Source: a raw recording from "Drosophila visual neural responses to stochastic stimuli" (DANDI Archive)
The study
The authors image neurons of the motion-detection circuit in the optic lobe of living fruit flies during visual stimulation, and alter ion channel expression in single cell types to ask how the timing of excitatory and inhibitory inputs affects the speed tuning of motion detection. Mi1 is one of the excitatory medulla inputs to the direction-selective T4 (light-edge) cells.

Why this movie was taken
It is one of many recordings of Mi1 responses, here from a female control fly with no manipulation listed; other flies in the set express the bacterial sodium channel NaChBac in Mi1. One panel shows two-photon fluorescence (930 nm excitation) of Mi1 axons with GCaMP6f, brighter when calcium rises. The clip is an excerpt of a longer session, 195 frames over 59.69 s, each the average of 4 raw frames (stated rate 13 Hz; the file header disagrees), so fast changes are blurred. Visual stimuli were used, but what was shown during this clip is not stored. Horizontal stripes or uniform flicker are probably stray stimulus light. Stored frames appear already motion-corrected, which can leave black margins and jumps. Contrast is fixed within the clip; scale is not recorded, and orientation may be rotated or mirrored. The excerpt was not chosen for its content and may be uneventful.

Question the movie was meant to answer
Does calcium in the axons of unmanipulated Mi1 neurons change during a visual-stimulus session, and if so, where and with what time course?

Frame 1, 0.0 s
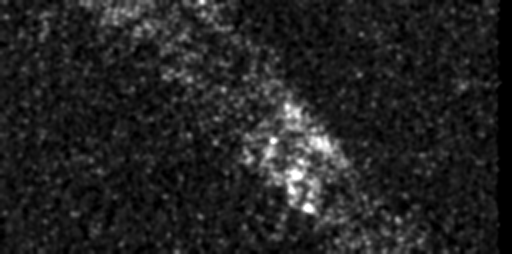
Mi1 is a columnar neuron of the fly's ON motion pathway, with one cell serving each point in visual space. In other work, light hyperpolarises L1, and the resulting fall in its glutamate release relieves the inhibition of Mi1, so a local brightening lets Mi1 depolarise; GABAergic inhibition also contributes, so this is not the only route (PMC6845231). Its axon ends in the deep medulla (layers M9–M10), where it releases acetylcholine onto T4 dendrites; T4 compares this fast excitation with differently timed inputs to compute direction. Depolarisation opens voltage-gated calcium channels in the terminal, and GCaMP6f reports the calcium that results, smoothed by its own kinetics and by frame averaging. This control fly provides the unaltered time course against which NaChBac-expressing Mi1 cells can be compared.

At this moment the Mi1 axons form an oblique band, probably the terminal layer crossing neighbouring columns. One cluster in the middle of the band is much brighter than its dim flanks, and within it compact bright spots, probably synaptic swellings, surround darker gaps likely filled by unlabelled neurites. The cluster may hold raised calcium because its columns view a brighter or recently changed part of the scene, but stronger expression or better focus would look the same. One noisy frame cannot separate these; a rise or fall over time could.

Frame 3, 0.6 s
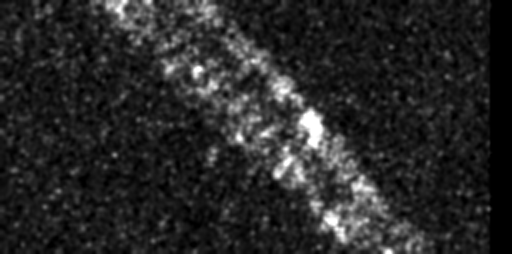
The Mi1 terminals cannot yet be shown to have fired, because the tissue in the focal plane probably changed as the brain moved. The flanks brighten over 0.6 s until labelled axons fill the band, while the compact cluster loses its shape. The individual swellings do not keep their places: an intense patch appears farther along the band at 0.3 s, and at 0.6 s a similar patch lies nearer the middle. Calcium rising within fixed boutons should brighten the same spots.

A wide-field light increment could raise calcium across many columns this fast, and a moving edge could recruit them in sequence, so a real response may be mixed in. The axons now line both margins of the band around a dimmer core, perhaps two levels of arborisation within the layer. Labelled axons run well into the flanks at this depth, but they need not be the ones that lay there at the start, so stronger expression or raised calcium in the first cluster both remain possible.

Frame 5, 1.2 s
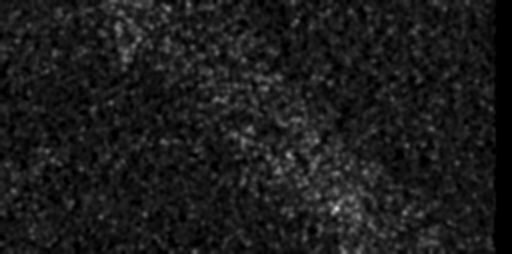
The Mi1 terminal layer has probably slipped largely out of the focal plane, carried by movement of the brain, so this near-disappearance should not be read as the neurons falling silent. At 0.9 s the axons in the flanks dim while two neighbouring patches on one margin stay intense. By 1.2 s those patches are gone too, leaving a faint, diffuse band without recognisable swellings.

A light decrement could lower Mi1 calcium by releasing L1's glutamatergic inhibition onto it, but the signal would then decline at the pace of calcium clearance and GCaMP6f unbinding, which takes a few hundred milliseconds in other neurons. Saturated boutons reaching almost background within 0.3 s would be fast for that, and terminals at rest should still show a dim version of the same pattern. Some calcium decay may be mixed in. If the same swellings return in place, that would support movement, though it would not exclude a response.

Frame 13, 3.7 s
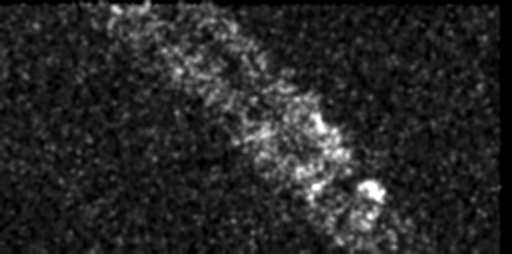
The Mi1 terminal layer comes back into view and then stays put long enough to follow the same swellings, which gives a first local candidate for a calcium change. The axons are still faint at 1.5 s. By 2.2 s a cluster of swellings surrounds a dark gap, with dimmer flanks, much like the arrangement at the start.

The cluster keeps its place until 3.4 s. Part of its brightening by 2.2 s is probably the layer coming into focus, but its swellings then stay bright for about a second and weaken by 3.4 s, while swellings on the opposite margin brighten slightly. One set of terminals dimming beside another that does not fits calcium being cleared in a few columns better than uniform loss of focus, though a small tilt could add to it. At 2.5 s thin processes cross the band between its two bright margins, probably axon shafts or branches joining two levels of arbor. Short fragments outside one margin may be axon segments entering the layer.

At 3.7 s the pattern is replaced within about 0.3 s: axons fill the flank and an intense patch appears farther along the opposite margin. Different axons have probably entered the plane as the brain moved, though a local calcium rise there remains possible.

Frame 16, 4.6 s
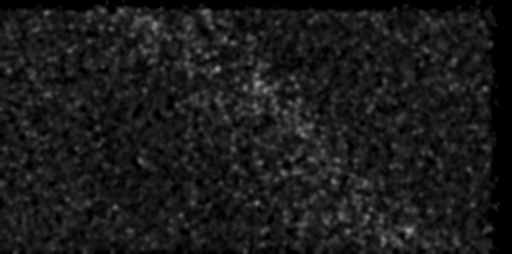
The Mi1 terminal layer has probably passed through the focal plane again, because this interval repeats the opening of the clip: the central cluster, an intense patch farther along, filled flanks, isolated patches and then near-disappearance return in the same order about 3.4 s later. That recurrence favours a rhythmic shift in depth, from brain movement or possibly stepped focus. A repeating stimulus could also impose such timing, but would not readily explain why different axon profiles replace one another.

At 4.0 s the terminals form two rows along the band's margins, strengthening the case for two levels of arbor. Bright clumps spaced along one row may be terminals of neighbouring columns. By 4.3 s both rows dim, leaving a ring-like clump around a darker centre, probably one column's arbor enclosing unlabelled neurites. By 4.6 s only faint, diffuse signal remains; calcium clearance may contribute, but no response can be isolated.

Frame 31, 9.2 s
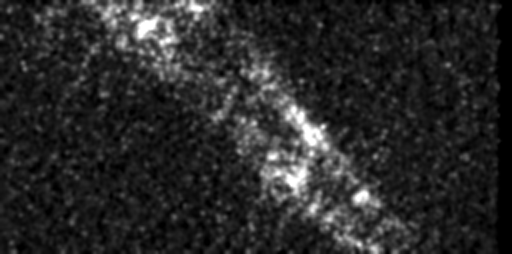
One Mi1 flank arbor gives a good candidate for a local calcium rise, because it brightens strongly while the layer is back in its steady view. Before that, an intense swelling on one margin at 5.2–5.5 s fades in place by 5.8 s, which calcium clearance could explain. The layer then repeats its cycle: a faint band at 6.2 s, two dim rows of clumps at 6.8 s and near-disappearance at 7.4–7.7 s. The losses at 1.2, 4.6 and 7.4 s are about 3 s apart, so the brain keeps moving through the focal plane in a loosely regular rhythm.

By 8.3–8.6 s a ring-like arbor and an intense swelling in the flank are visible, with a thin process, probably an axon shaft, leaving that swelling outside the layer. The swelling roughly doubles from 8.0 to 8.6 s and keeps its place to 9.2 s; the layer is still settling into view at 8.0 s, but most other terminals gain less. Depolarisation opening presynaptic calcium channels would do this. At 9.2 s the terminals along the opposite margin and in the cluster brighten too, but the shaft fades and the ring changes shape as the next shift begins, so depth probably contributes to that part.

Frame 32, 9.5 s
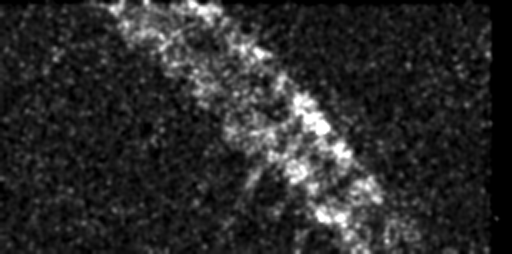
The Mi1 layer has moved on to the other part of its cycle, so the bright flank arbor can no longer be followed. The intense flank swelling is gone, the central cluster has shrunk to a compact ring-like clump, and a solitary clump farther along has given way to a looser ring. All of this happened within 0.3 s together with a further alignment shift, which fits new axon profiles entering the focal plane. The loss of the swelling therefore says nothing about calcium decay in it. Terminals along the opposite margin stay bright and now form a longer row of clumps, so some sustained calcium there remains possible.

The view resembles the two-row arrangement at 4.0 s, supporting two levels of arbor, with separate clumps perhaps belonging to neighbouring columns. A thin process, probably an axon shaft, now approaches the layer from the same side as the shaft seen at 8.6 s. If Mi1 axons enter there, as their descent from outer medulla layers would predict, that side faces the distal medulla.

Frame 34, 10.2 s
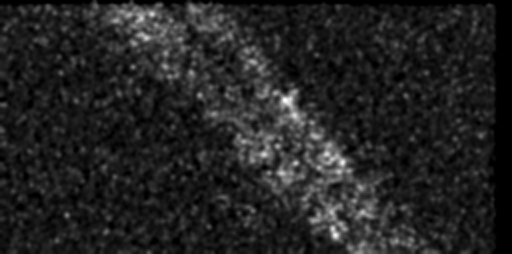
The Mi1 terminals show no calcium transient that can be followed within the same boutons here, since the layer is displaced and each view brings different axon profiles into the plane. At 9.8 s the row of clumps has given way to two intense patches, one on each margin and roughly facing each other across the band. They may be the two arbor levels of a single Mi1 column, because one neuron's shaft links both levels and would carry the same depolarisation to each. Columns on one flank dim sharply while those on the other stay moderately bright, so local activity there is possible, but stronger expression in that cell would look similar.

By 10.2 s both patches are gone, leaving two dim, grainy rows. Calcium clearance and GCaMP6f unbinding could contribute, but they should leave a fainter copy of the same arbors, whereas the remaining clumps sit elsewhere. The layer has therefore probably shifted in depth again, as it did when isolated patches vanished between 0.9 and 1.2 s.

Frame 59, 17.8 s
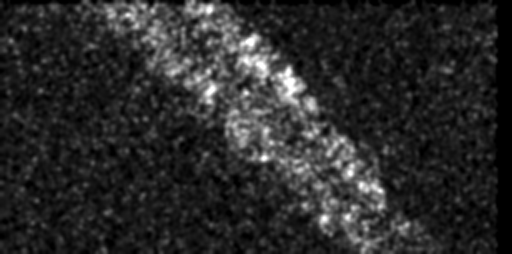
One Mi1 arbor returns to the focal plane each time the layer settles, and its brightness differs from visit to visit, which makes a local calcium change probable. An intense patch on one margin appears at 11.1–11.4 s, is absent at 12.6 s, and reappears in the same place at 14.2 and 16.6 s. It is about twice as bright at 11.1–11.4 s as at 13.5–13.8 s, when neighbouring arbors are also in view, and it falls to about a third between 16.6 and 17.2 s, faster than the layer around it. At 11.1–11.4 s a second swelling across the band brightens with it, as expected if one neuron's axon feeds both arbor levels. Small differences in depth could add to this, but would not readily single out one column.

The absences at 12.6 and 15.4 s come when the layer is displaced and other clumps fill the plane, so they are not pauses in firing. By 17.8 s both rows of terminals are bright along most of the layer around a dimmer core, again fitting two arbor levels. This too coincides with a displacement, and every earlier displacement brightened both rows, so a calcium rise shared by many columns need not be invoked.

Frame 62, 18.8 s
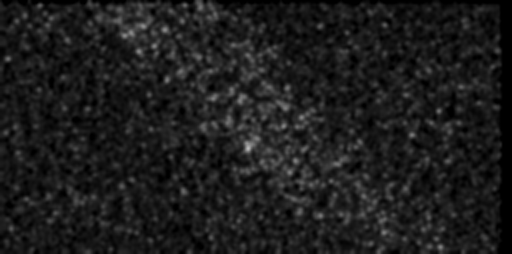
The Mi1 terminal layer has probably moved through several depths and then largely left the focal plane, so the fading by 18.8 s is weak evidence that the neurons went quiet. Both rows of terminals stay visible until 18.5 s, but their profiles change at each step: the clumps on one margin become a narrower, more continuous strip at 18.2 s, then separate patches, with the most intense ones in new places.

By 18.8 s both rows and those patches have collapsed into a faint, diffuse band within 0.3 s. A light decrement could let calcium fall across many columns, and GCaMP6f can lose much of its signal in that time, but resting arbors should leave a dimmer copy of their two-row pattern. The sequence from filled rows to isolated patches to near-disappearance also repeats 0.6–1.2 s and the later cycles, about 3 s apart, so it belongs to the rhythmic movement of the brain. Some cycles are brighter than others, this one among them, which could reflect differences in calcium that the movement hides.

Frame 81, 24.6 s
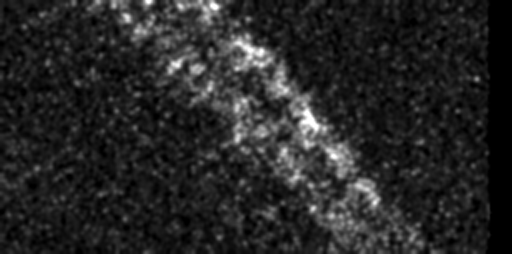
One Mi1 column very probably shows a calcium transient, the clearest so far, because both of its arbor levels rise and decay in place while their neighbours stay dim. After the layer returns at 22.2 s, two sites facing each other across the band are faint at 22.5 s, intense at 22.8 s, weaker at 23.1–23.4 s and near their starting level by 23.7 s. The alignment barely changes over this second, other arbors change little, and a process outside the layer stays faintly visible through most of it, so a pass through the focal plane is a poor explanation. One neuron's shaft would carry the same depolarisation to both levels, and the rise within 0.3 s followed by decay over about 0.9 s suits calcium entry, clearance and GCaMP6f unbinding. The facing pair resembles that at 9.8 s. Without the stimulus record, what excited this column is unknown.

By 24.6 s clumps brighten along both margins, most strongly opposite the presumed axon-entry side, and the pair is no longer distinguishable. The large alignment shift and new profiles favour tissue movement, as for the bright patch seen alone at 21.5 s. Between 19.7 and 20.6 s two swellings on that margin also keep their places, with only modest changes.

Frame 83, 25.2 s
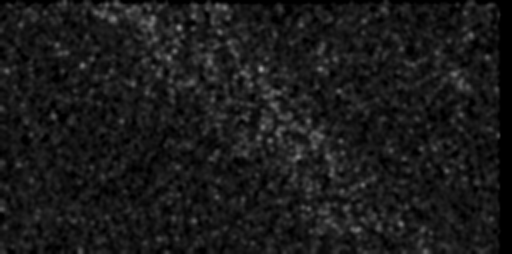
The Mi1 terminal layer has probably slid out of the focal plane once more, so the bright rows at 24.6 s cannot be read as a calcium rise that then decayed. By 24.9 s the arbors along both margins dim, and the nearly continuous strip opposite the presumed axon-entry side is reduced mainly to two neighbouring intense clumps. By 25.2 s those are gone as well, leaving a faint, grainy trace of the layer.

This order, filled rows, then two clumps on one margin, then near-disappearance, closely repeats 0.6–1.2 s and resembles the loss at 18.8 s. A recurring light decrement could impose such timing by releasing L1's inhibition onto Mi1. Calcium clearance alone, however, should dim the same boutons in place, whereas the remaining clumps do not match the earlier pattern. A repeated pass through similar depths, by brain movement or stepped focus, remains the better explanation, though some calcium decline may be hidden within it.

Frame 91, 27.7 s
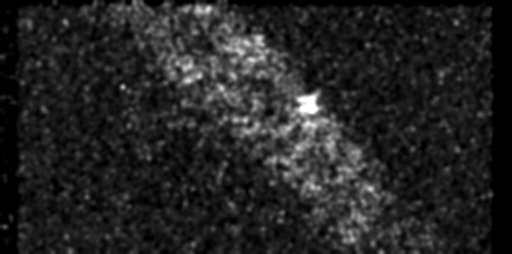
One group of Mi1 terminals probably shows another brief calcium rise and its clearance, because it brightens and fades while its position is kept. The layer is still nearly invisible at 25.5 s and faint at 25.9 s. By 26.2 s a bright patch with a short strip of swellings lies on one margin, at the site that led the pair at 22.8 s; it is dimmer by 26.5 s and reduced to a faint spot by 26.8–27.4 s. A clump farther along the same margin does not follow this fade, being as bright at 26.8–27.1 s as at 26.2 s, so uniform loss of focus does not explain it. The layer was still settling at 25.9 s, so the rise is less secure than the fall, and a tilt in depth could add to both because the loop of processes between the margins changes shape.

By 27.7 s both rows of terminals brighten within 0.3 s, and a compact, intense patch appears farther along that margin. A shared light response is possible, but the large alignment shift and new arbor pattern again favour different axons entering the focal plane, as in each earlier cycle.

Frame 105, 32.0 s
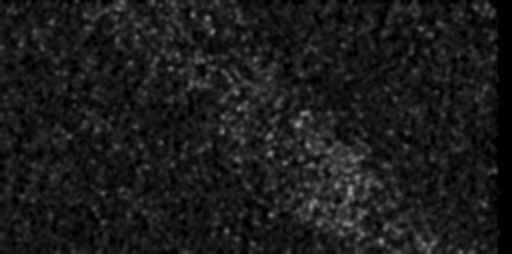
Several Mi1 arbors brighten together over about 1.3 s while the layer holds its position, a fair candidate for calcium rising in a few columns at once. The intense patch returns to its usual place at 28.9 s and fluctuates there. From 29.2 to 30.5 s a swelling nearer the middle of the same margin roughly doubles, and swellings in the central cluster and a flank clump on the other margin also brighten, the flank clump peaking at 30.2–30.5 s and easing by 30.8 s. Terminals between the flank and the centre stay dim, so this is not the whole layer coming into focus, although a slow drift in depth could contribute. Mi1 responses to a single light step are usually faster, so repeated or changing light would suit such a gradual rise better.

By 31.4 s the layer sharpens into two rows joined by fine processes, with a large alignment shift, and the flank clump is gone. This is the displaced part of the cycle, so the bright clumps there and the missing flank clump cannot be read as calcium moving between columns. By 32.0 s only a diffuse trace remains, because the terminals have probably left the plane.

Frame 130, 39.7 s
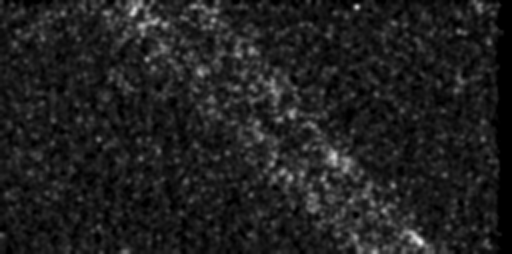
One small group of Mi1 terminals probably shows a brief calcium transient of its own. A clump lies at nearly the same place on one margin at 33.2, 35.7, 38.5 and 39.7 s, views with similar alignment. It is dim around 35–36.6 s although that part of the layer is in view. At 38.2 s it is faint, by 38.5–38.8 s compact and bright while both rows around it stay dim, and by 39.1 s it has lost about half its signal, before recovering somewhat at 39.7 s. Calcium entry into one column followed by clearance over roughly half a second fits this, since a change in focus should have altered its neighbours too.

The wider layer still moves in depth. Two rows with fine processes fade to near-disappearance at 34.5 s and return faintly. At 37.2 s both rows brighten, with an intense patch facing a weaker clump across the band, again consistent with one neuron's two arbor levels. A shared light response is possible, but that peak coincides with a large alignment shift and a different arbor pattern, so new axons probably entered the plane.

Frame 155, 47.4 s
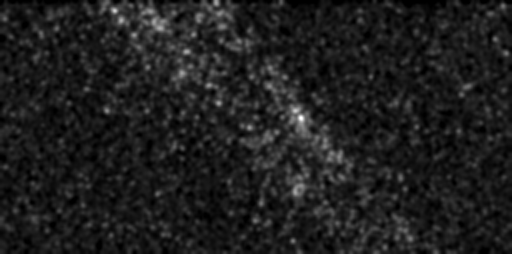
The Mi1 arbor noted at 39.7 s brightens further by 40.0 s while the layer is in its steady view, but the filled rows at 40.9 s belong to another displacement of the brain. By 40.9 s the alignment has shifted nearly as far as in the earlier bright views, and a second intense clump appears farther along the same margin where little was seen before. A wide-field light increment could depolarise many columns this way, yet every displacement so far has brightened both rows, so no shared calcium rise is needed.

The layer is almost lost at 41.9 s, is seen as a dim loop of processes at 42.2 s, shows two bright spots at 43.7 s, and nearly vanishes again at 44.9 s after the next displacement.

At 46.2 s an intense patch returns near the original clump, having been at row brightness at 45.9 s, and weakens over the next second. Meanwhile a different swelling on the same margin, near a 43.7 s spot, climbs steadily from about 46.2 s and is intense by 47.4 s, when a small ring is visible near the other margin. One arbor falling as its neighbour rises in place suggests that adjacent columns are responding in turn, although the stimulus that would drive this is not recorded.

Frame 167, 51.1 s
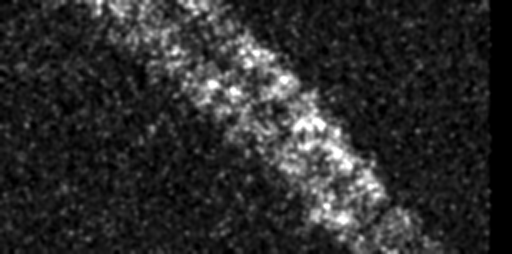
One Mi1 flank arbor probably shows a calcium rise, because it brightens and then weakens without losing its place. It emerges at 49.2 s, about doubles by 49.5 s, stays intense to 50.2 s and is dimmer at 50.5 s. Alignment hardly changes over this stretch, and the central cluster, with its swellings around dark gaps, keeps about the same brightness, so the plane is steady. A swelling on the opposite margin also rises by 49.8–50.2 s and then falls sharply. Several columns seeing different parts of a stimulus would produce this, with a plateau of about 0.7 s suggesting sustained depolarisation rather than one brief event.

On either side of this stretch, the layer is displaced. Two sharp rows at 48.0 s almost vanish by 48.6 s, a loss that follows each displacement and so is better explained by the layer leaving the plane than by a light decrement. At 51.1 s both rows become intense within 0.6 s, which a shared ON depolarisation could drive. However, broader clumps and a partly filled core replace the earlier pattern with a large alignment shift, favouring new axon profiles entering the plane. These rows are the brightest displaced view so far, so raised calcium may add to the effect.

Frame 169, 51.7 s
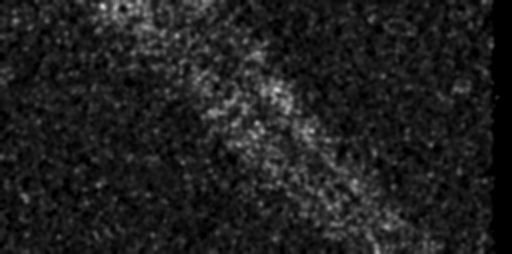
The Mi1 terminals lose the brightness they gained at 51.1 s within 0.6 s, most likely because the layer again drifted out of the focal plane, with some calcium decline possibly mixed in. By 51.4 s both rows dim in the flank where they had been brightest, while one arbor on the more intense margin stays bright in nearly the same place and its swellings rearrange into an arc. This order, filled rows, then a few clumps on one margin, then a faint band, repeats 0.6–1.2 s and 24.6–25.2 s.

By 51.7 s two dim clumps remain near the sites of the intense ones. Calcium clearance would leave such a copy, but so would the layer leaving the plane gradually, because similar clumps on that margin are the last to go in earlier cycles too. The arc is also lost, and a small ring and spot appear outside the same margin as the layer dims, which favours new tissue entering the plane. Since presumed axon shafts enter from the other side, these profiles may belong to another labelled neurite rather than to Mi1 axons.

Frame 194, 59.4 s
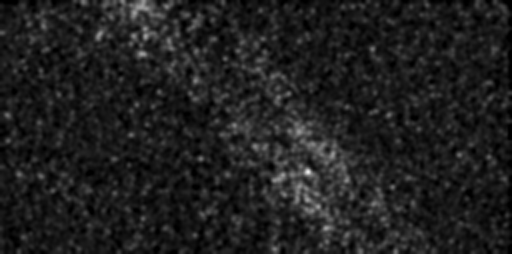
One Mi1 flank arbor shows a further probable calcium transient while the layer is in its steady view: faint at 52.6 s, it about doubles by 52.9 s and sinks back by 53.9 s in the same place, as calcium entry followed by clearance would do. Central terminals change little at its onset. A patch on the opposite margin likewise brightens for a single frame at 56.9 s, too briefly to separate from noise or a small depth change.

The larger changes again follow the movement of the brain. Both rows brighten at 54.8–55.1 s and nearly vanish by 55.4 s; they brighten once more at 58.2–58.8 s and are gone by 59.1 s, each time with a large alignment shift. A wide-field light increment could drive such rises across both arbor levels, but none is needed. The intense swelling at 58.2 s lies close to the 56.9 s patch, yet at another depth it may be a different arbor.

A small spot outside the layer recurs between 52.6 and 56.9 s and is lost when the layer is displaced. Its brightness at 55.4 s does not show that the plane was steady, because it reappears as the displaced layer leaves. It lies on the side away from the entering shafts, so it may not be an Mi1 axon.

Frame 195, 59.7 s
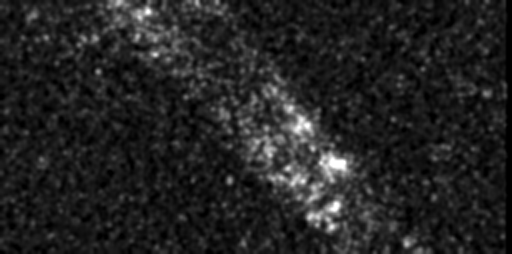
The Mi1 terminals brighten along both margins within 0.3 s as the layer settles back into its steady view, so focus and a local calcium rise are probably combined. At 59.4 s the layer is still returning after the displacement, and part of any rise here is the terminals coming into the plane. On the margin nearer the presumed axon-entry side, a diffuse patch becomes a distinct clump in nearly the same place. Across the band an intense swelling appears where there was only weak signal, at the site of the patch that was brightest at 11.4 s, and the terminals facing it brighten too. A column with both arbor levels depolarised by a light increment could do this, and GCaMP6f can rise within such a step.

The increase is uneven: the far flank, which was already labelled, gains little. A sharp spot in the core at 59.4 s disappears while new clumps and fine processes come into focus, although the alignment changes only slightly.

The clip ends before any decay can be followed here. The largest swings across the layer follow the brain's movement, but in the steady views single Mi1 columns have repeatedly brightened and faded in place, so local calcium responses are probable even though their stimulus and full time course are unknown.

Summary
Mi1 neurons carry ON signals, one cell per visual column. In other work, light hyperpolarises L1 and relieves its glutamatergic inhibition of Mi1, with GABAergic inhibition also involved (PMC6845231); Mi1 axons then excite T4 with acetylcholine. Depolarisation admits calcium into the terminals, which GCaMP6f reports. Here the terminals form a band, often two rows around a dimmer core (9.2, 24.6 s).

Two things happen at once. The brain moves rhythmically: about every 3.2 s (2.5–3.7 s, 19 times) the layer shifts sideways and in depth, both rows brighten, and the terminals nearly vanish within about 0.6 s before returning (1.2, 4.6, 18.8, 25.2, 44.9, 55.4 s). The same arbor patterns recur in order each time, so movement explains the large swings; its cause is not recorded. Between shifts the same arbors stay in view for one to two seconds, and there single sites brighten and fade in place (8.0–8.9, 22.5–23.7, 25.9–27.1, 38.2–39.1, 49.2–50.5, 52.6–53.9 s), with different sites active in different cycles.

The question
Probably yes, locally. Across the whole band, GCaMP6f fluorescence follows the movement, so no shared calcium response can be shown. Within the steady views, individual columns change two- to threefold while neighbours do not, and position in the cycle accounts for at most about a fifth of this variation. The best case is a pair of facing sites that rises within 0.3 s and decays over about 0.9 s (22.5–23.7 s); a flank arbor instead holds a plateau of about 0.7 s (49.5–50.2 s). Sites that change together tend to lie across the band, along the direction of the entering axon shafts, rather than along it, as expected for single columns. Small depth changes could still add to these signals. The 0.3 s frames (on the stated 13 Hz clock), steady views under 2 s and missing stimulus record prevent a full time course or a link to light, and a single control fly offers no comparison with NaChBac.

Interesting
1. Facing sites in the two rows often change together (11.1–11.4, 22.8 s), so each pair is probably two arbor levels of one Mi1 neuron sharing a depolarisation. The columnar pattern is fairly secure; that one axon joins both levels is inferred. Sparse labelling with a depth stack would test it.

2. Neighbouring columns take turns: one arbor fades as another on the same margin climbs (46.2–47.4 s), and a flank arbor rises while the central cluster stays level (49.2–50.2 s). They could be viewing different parts of the stimulus. My confidence is moderate. Local flashes with volumetric imaging and a calcium-insensitive red marker would test it.

3. The brain's rhythmic shift resembles a muscular or other body rhythm more than a fixed clock, because its interval varies, but this is a guess. Filming the fly's body, or tracking the red marker in depth during imaging, would show its source and let calcium be separated from movement in every cycle.

